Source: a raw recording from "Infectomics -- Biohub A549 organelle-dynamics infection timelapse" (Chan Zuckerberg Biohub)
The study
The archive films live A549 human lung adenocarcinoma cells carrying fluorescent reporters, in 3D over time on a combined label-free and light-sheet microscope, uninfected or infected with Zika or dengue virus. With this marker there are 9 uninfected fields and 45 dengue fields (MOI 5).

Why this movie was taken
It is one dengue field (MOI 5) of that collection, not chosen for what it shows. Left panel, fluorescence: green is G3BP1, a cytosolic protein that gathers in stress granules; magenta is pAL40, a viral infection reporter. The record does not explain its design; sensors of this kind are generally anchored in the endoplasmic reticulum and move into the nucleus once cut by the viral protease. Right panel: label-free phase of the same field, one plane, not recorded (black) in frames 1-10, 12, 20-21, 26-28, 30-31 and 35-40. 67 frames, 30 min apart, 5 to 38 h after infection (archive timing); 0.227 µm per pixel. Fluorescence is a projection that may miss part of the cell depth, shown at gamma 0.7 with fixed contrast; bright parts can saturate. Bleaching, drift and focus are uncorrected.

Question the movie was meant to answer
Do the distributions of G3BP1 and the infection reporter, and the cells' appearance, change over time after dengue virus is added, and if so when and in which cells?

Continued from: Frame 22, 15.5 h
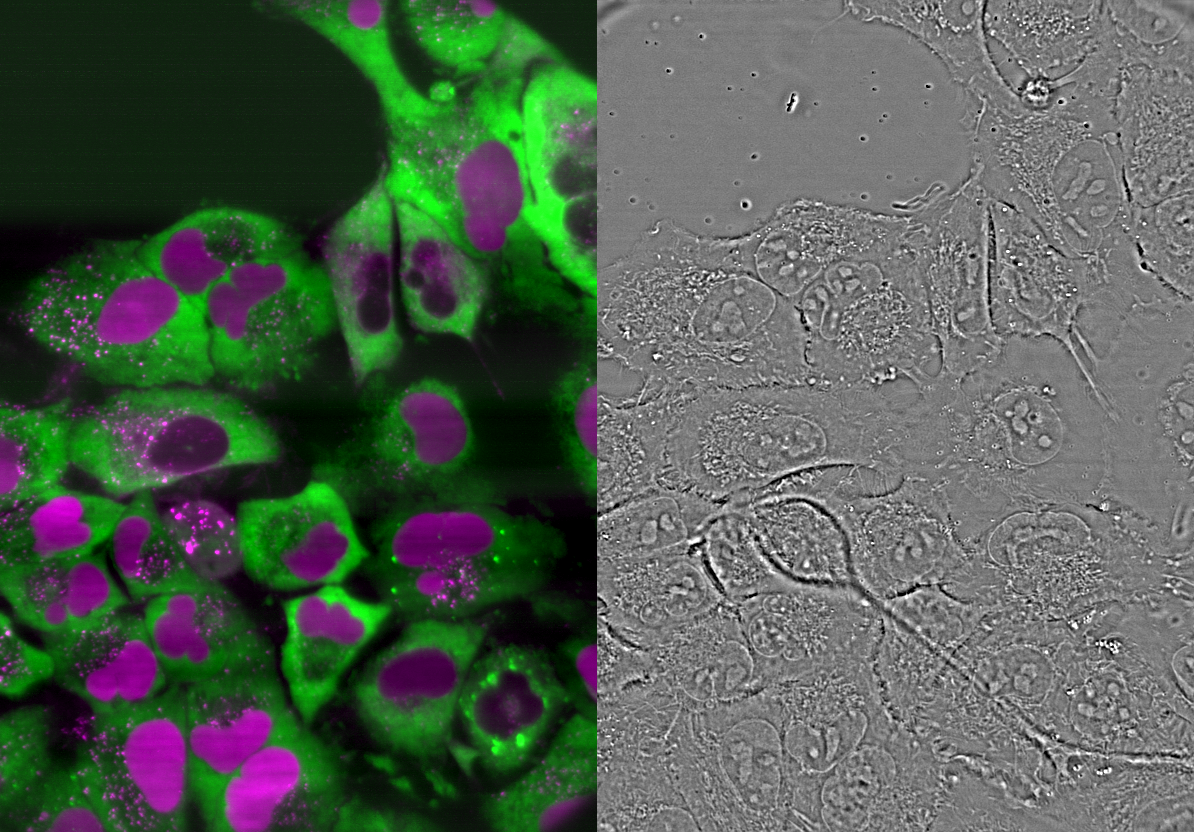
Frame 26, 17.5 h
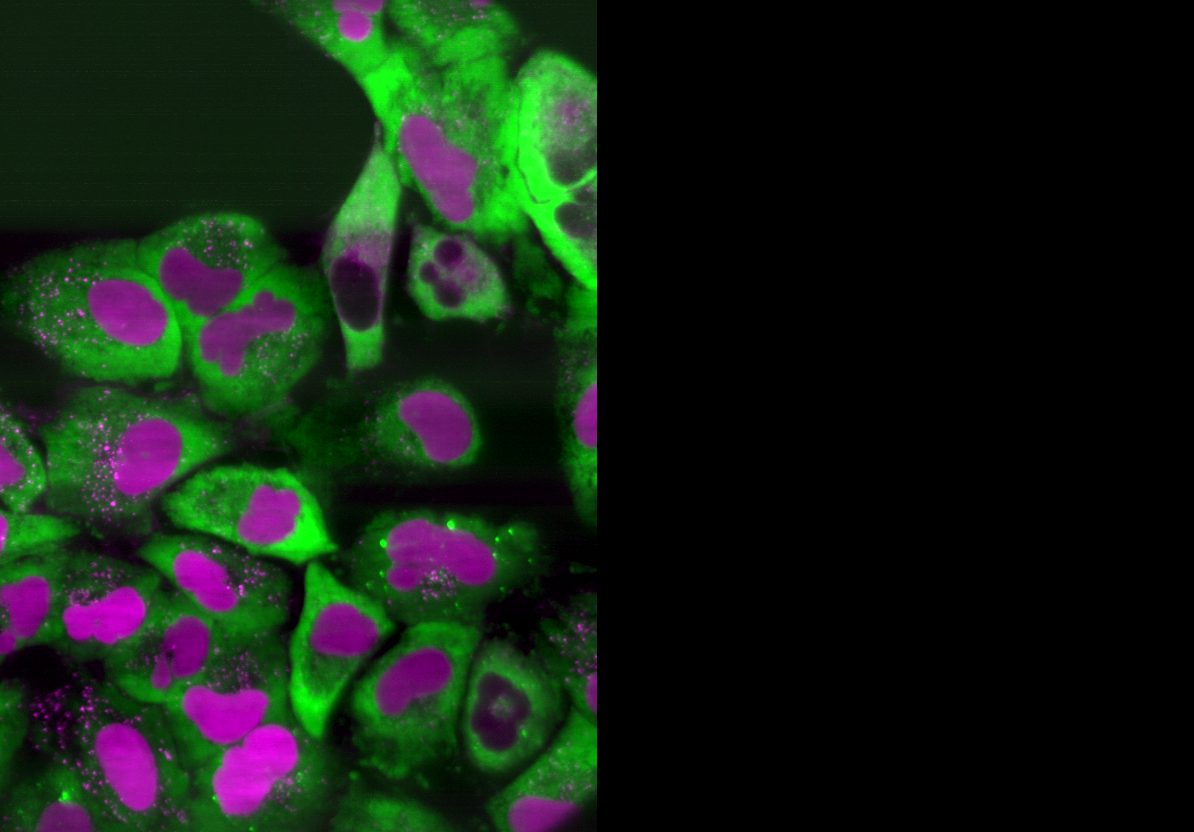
Dengue protease probably becomes active in a late-switching cell. The cell with the perinuclear puncta cluster, whose nucleus stayed dark through earlier frames, fills that nucleus with pAL40 from about 15.5 h, and the nuclear signal more than triples by 17.5 h. It stays spread and does not divide in this interval, so re-import after mitosis cannot explain the rise, and cleavage is the better reading. Its G3BP1 stays smooth and its puncta remain. The smooth sister of the granule-bearing cell also gains nuclear pAL40 without granules, while the elongated pair above stays low.

The second stress-granule wave reverses: granules shrink and thin out from 16 h and only small traces remain by 17.5 h, as if translation recovered. The nucleus of this cell is still much dimmer than its sister's, but its pAL40 now matches the cytosol, so slow entry of released reporter may be starting.

The central pAL40-positive cell keeps its few marginal G3BP1 foci.

I was too ready to favor mitosis for the rounded puncta cell: it vanishes by 16 h without clear daughters. A thick body then appears briefly in phase near the far end of its fiber, so detachment or migration is possible.

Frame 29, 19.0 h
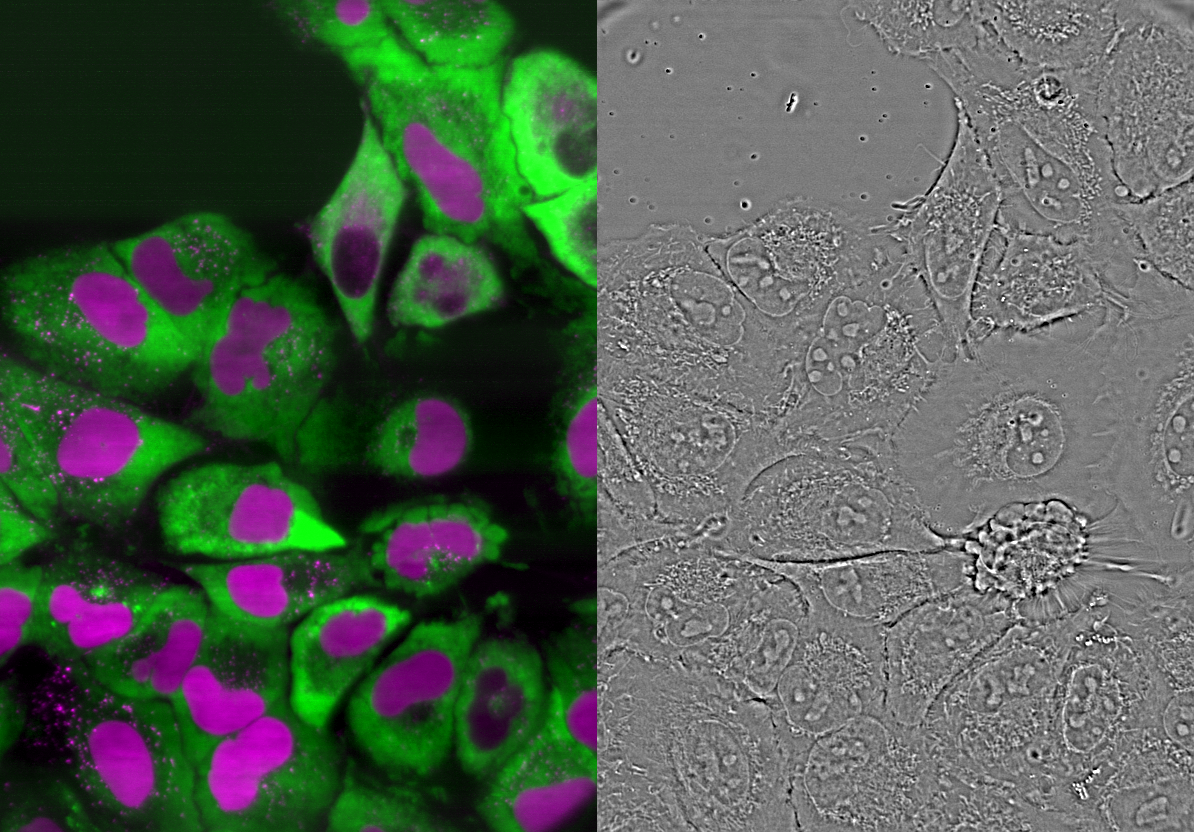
The central lobed-nucleus cell, among the first to fill its nucleus with pAL40, now appears to begin dying. It stays spread with its marginal G3BP1 foci through 18.5 h, then by 19 h contracts into a thick, blebbing body trailing retraction fibers, and phase shows blebs over its whole surface. Blebbing usually reflects actomyosin contraction tearing the cortex from the membrane, as in apoptosis. Mitosis is unlikely because the nucleus still holds pAL40, so its envelope is probably intact, though blebbing can be reversible. The bright foci are mostly lost from view; they may have dissolved or left the imaged depth. About 12 h separate the first nuclear pAL40 from this collapse, which fits infection-driven death without proving it.

The late-switching cell's nucleus brightened further to 18-18.5 h and has leveled off, supporting continued cleavage up to then. The elongated cell's nucleus stays dimmer than its cytosol, so it shows no activation. The former granule-bearing cell stays free of granules, while its nuclear pAL40 is now at or slightly above the cytosol. A lower-left cell with a bright pAL40 nucleus gains a small G3BP1 focus beside the nucleus and a few dots from 18.5 h, possibly a weak condensation in a protease-positive cell. Other pAL40-positive cells remain flat, so positivity alone does not bring immediate collapse.

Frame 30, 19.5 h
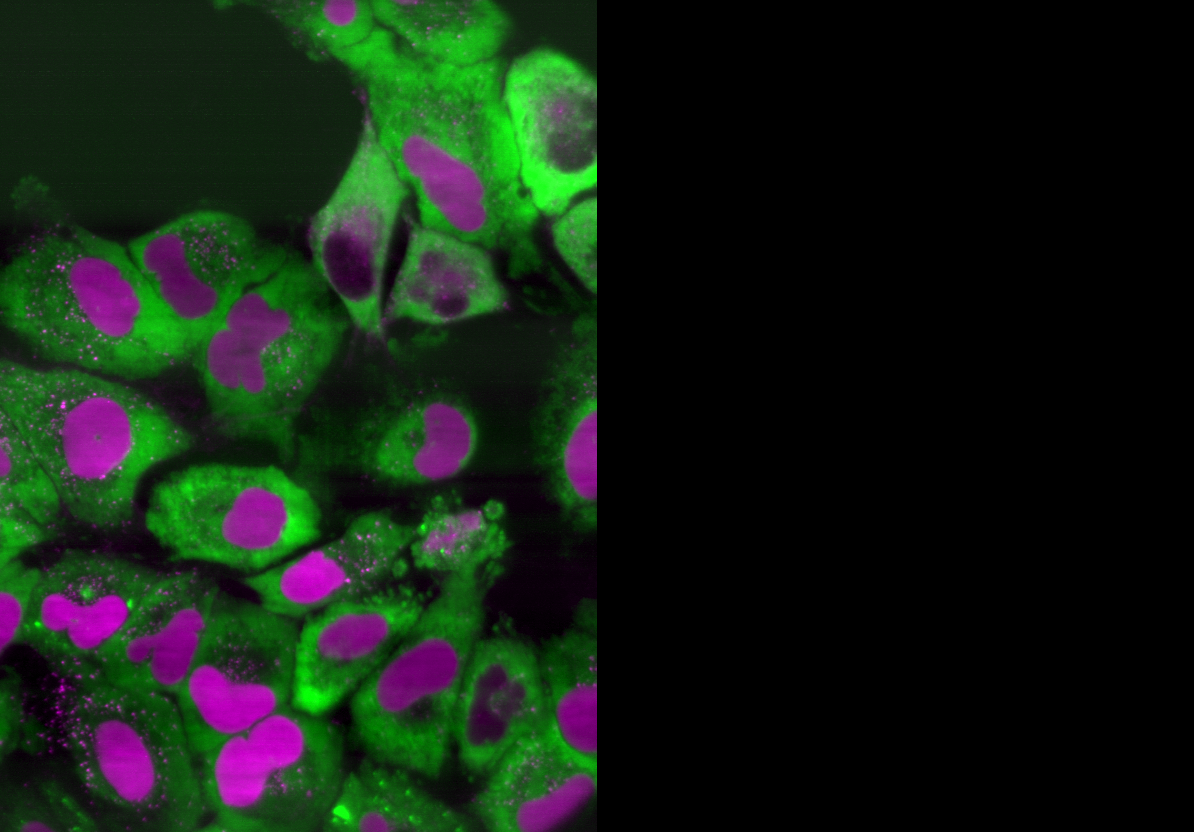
The central cell's collapse goes further, making death more likely than reversible blebbing. Its body shrinks to a fraction of its earlier area, and small G3BP1-rimmed blebs crowd around it, some apparently separate. pAL40, which outlined a clear nucleus at 19 h, is now dim, patchy and mixed with G3BP1, as expected if the nucleus is condensing or leaking. The imaged depth seems to have shifted toward the cells' bases, so part of this loss could be a lower slice through a tall body, and there is no phase image to check. A few bright G3BP1 foci are visible again, so they had not all dissolved.

The neighbors stay intact. The puncta-bearing cell beside it moves toward the vacated space, and a cell below extends a process there, probably because contact was lost. The late-switching cell's nucleus stays bright.

At the lower edge, a cell with a pAL40-positive nucleus shows bright G3BP1 foci, possibly new granules, though the depth shift may have revealed them.

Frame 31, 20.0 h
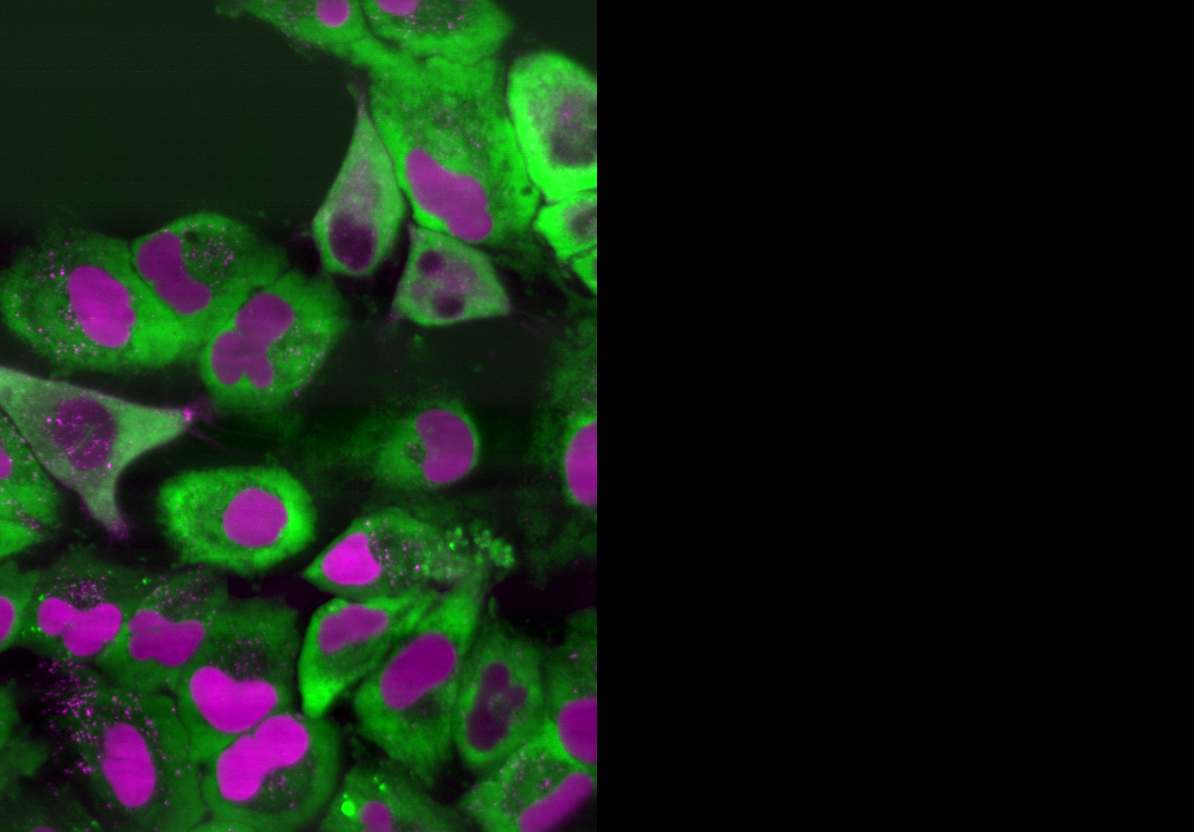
The late-switching cell, whose nucleus filled with pAL40 from about 15.5 h, loses most of that nuclear signal within 30 min and retracts. Its edges pull in to concave arcs between two anchored tips, and its cytosol gains a diffuse pAL40 signal, so reporter has probably leaked out of the nucleus rather than been destroyed. Early envelope opening before mitosis would explain both the leak and the retraction, but G3BP1 still looks largely excluded from the nuclear area; a selective leak or export failure, in early death or stress, remains possible. The elongated pair also has diffuse cytosolic pAL40, but its nuclei have been dimmer than the cytosol all along. Cells in uninfected fields look the same, so this is probably uncut reporter and not a leak.

The dying central cell loses its remaining pAL40-containing body from view, leaving a cluster of G3BP1-rich blebs against the puncta-bearing neighbor, which has shifted toward it. This strengthens death over reversible blebbing, although the body may have detached. The lower-edge cell keeps bright G3BP1 foci, making true granules likelier.

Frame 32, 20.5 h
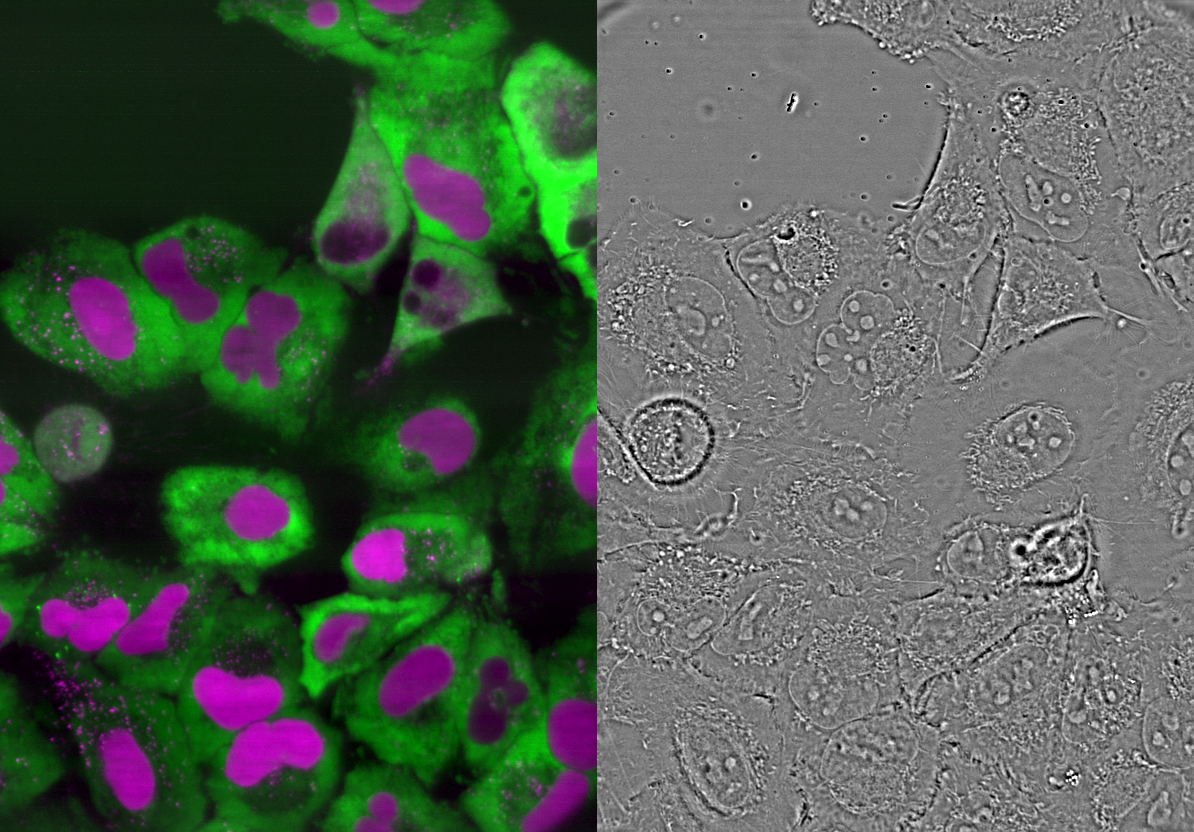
The late-switching cell that lost its nuclear pAL40 at 20.0 h has now rounded into a smooth sphere, so it was most likely entering mitosis. pAL40 and G3BP1 mix through most of the body, as expected once the nuclear envelope opens, and phase shows a smooth, thick edge with no blebs. A faint band across its middle may be aligned chromosomes, but early death is not excluded until daughters appear. This favors envelope opening over the selective leak I considered. The elongated pair stays spread, with nuclei still dimmer than the cytosol, so it shows neither reporter entry nor mitosis.

Phase also corrects my suggestion that the dying central cell had detached: a compact, crumpled body remains against the puncta-bearing neighbor, probably outside much of the fluorescence depth.

The lower-edge cell's bright G3BP1 foci are gone from view, so they dissolved quickly or left the imaged depth. Other pAL40-positive cells remain flat, with clear nucleoli.

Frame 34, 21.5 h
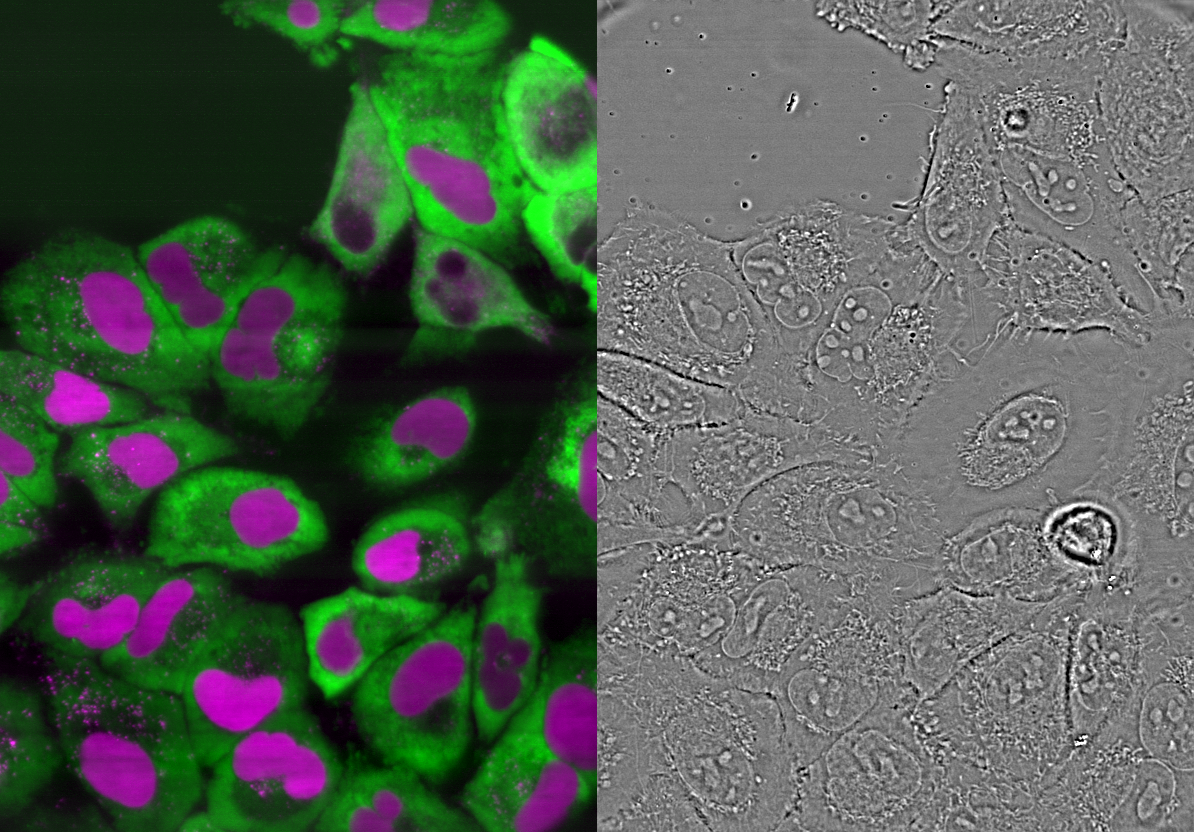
The late-switching cell that rounded at 20.5 h completes mitosis, and its daughters rebuild their nuclei quickly. By 21 h two spreading cells replace the sphere. pAL40 is already concentrated in their small nuclei and G3BP1 is largely excluded, so envelopes have closed and import has resumed. By 21.5 h the nuclei are larger and filled, and phase shows both daughters flattening. Because the mother's nucleus was positive before rounding, re-import of already released reporter explains this best. This settles the 20 h loss as early envelope opening, not a selective leak or death, and shows that a reporter-positive cell can still divide.

The dead central cell's remnant condenses from a crumpled, blebbed body into a small round one, making recovery unlikely.

In an upper lobed-nucleus cell, G3BP1 gathers into a mottled patch in the nuclear indentation, faint at 21 h and clearer at 21.5 h. A pAL40-positive cell at the right edge builds a brighter mottled mass against its nucleus over the same half hour. Vesicle-rich cytoplasm lies there in the first cell, so crowding or local thickness could explain its patch; the sharp brightening in the edge cell is harder to explain that way. Neither resembles the earlier peripheral stress granules.

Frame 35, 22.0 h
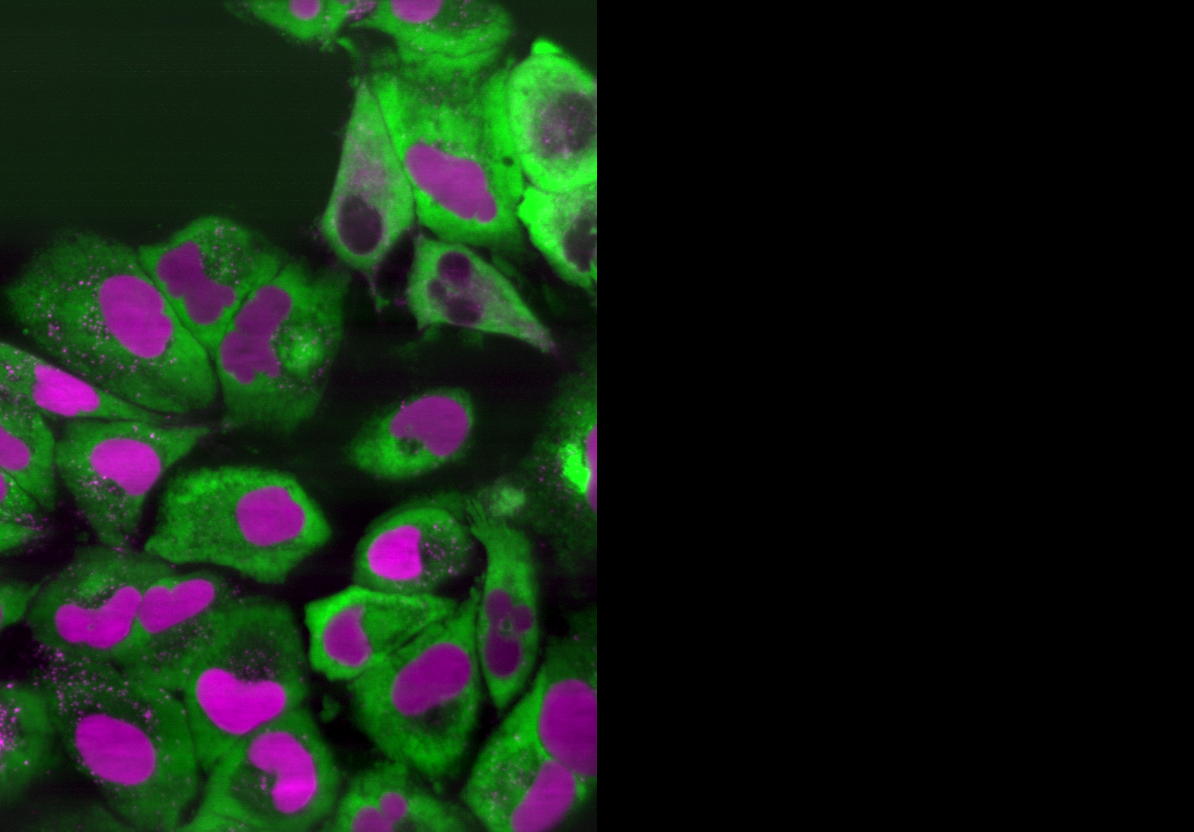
The daughter that made the two early waves of stress granules now crawls toward the dead cell's remnant, and its nucleus has become pAL40-positive. Fine, finger-like processes lead the way at 21.5-22 h while its nucleus advances about 8 µm past stationary neighbors, so it is moving into the vacated space. Its nuclear pAL40 has risen gradually since about 18 h and is now about twice the cytosol, well above the level at 12.5-14 h, and it has not divided meanwhile, so cleavage is the likely cause. The low reporter during its granule waves therefore did not mean that the cell was free of virus; it may have been infected late, or stressed before enough protease accumulated.

G3BP1 keeps condensing in the cell at the right edge, where the mass against the nucleus brightens and becomes more compact. The mottled patch in the upper lobed-nucleus cell persists for a third frame, with pAL40 puncta among it. In contrast, several other pAL40-positive cells have a G3BP1-poor zone in the same place, notably the isolated cell and the kidney-shaped nucleus below. Crowded Golgi, vesicles or centrosomal material could exclude cytosol there. Dengue replication membranes also gather beside nuclei in other work, but these reporters cannot identify them.

No divisions or deaths appear over this half hour, and other positive nuclei stay filled.

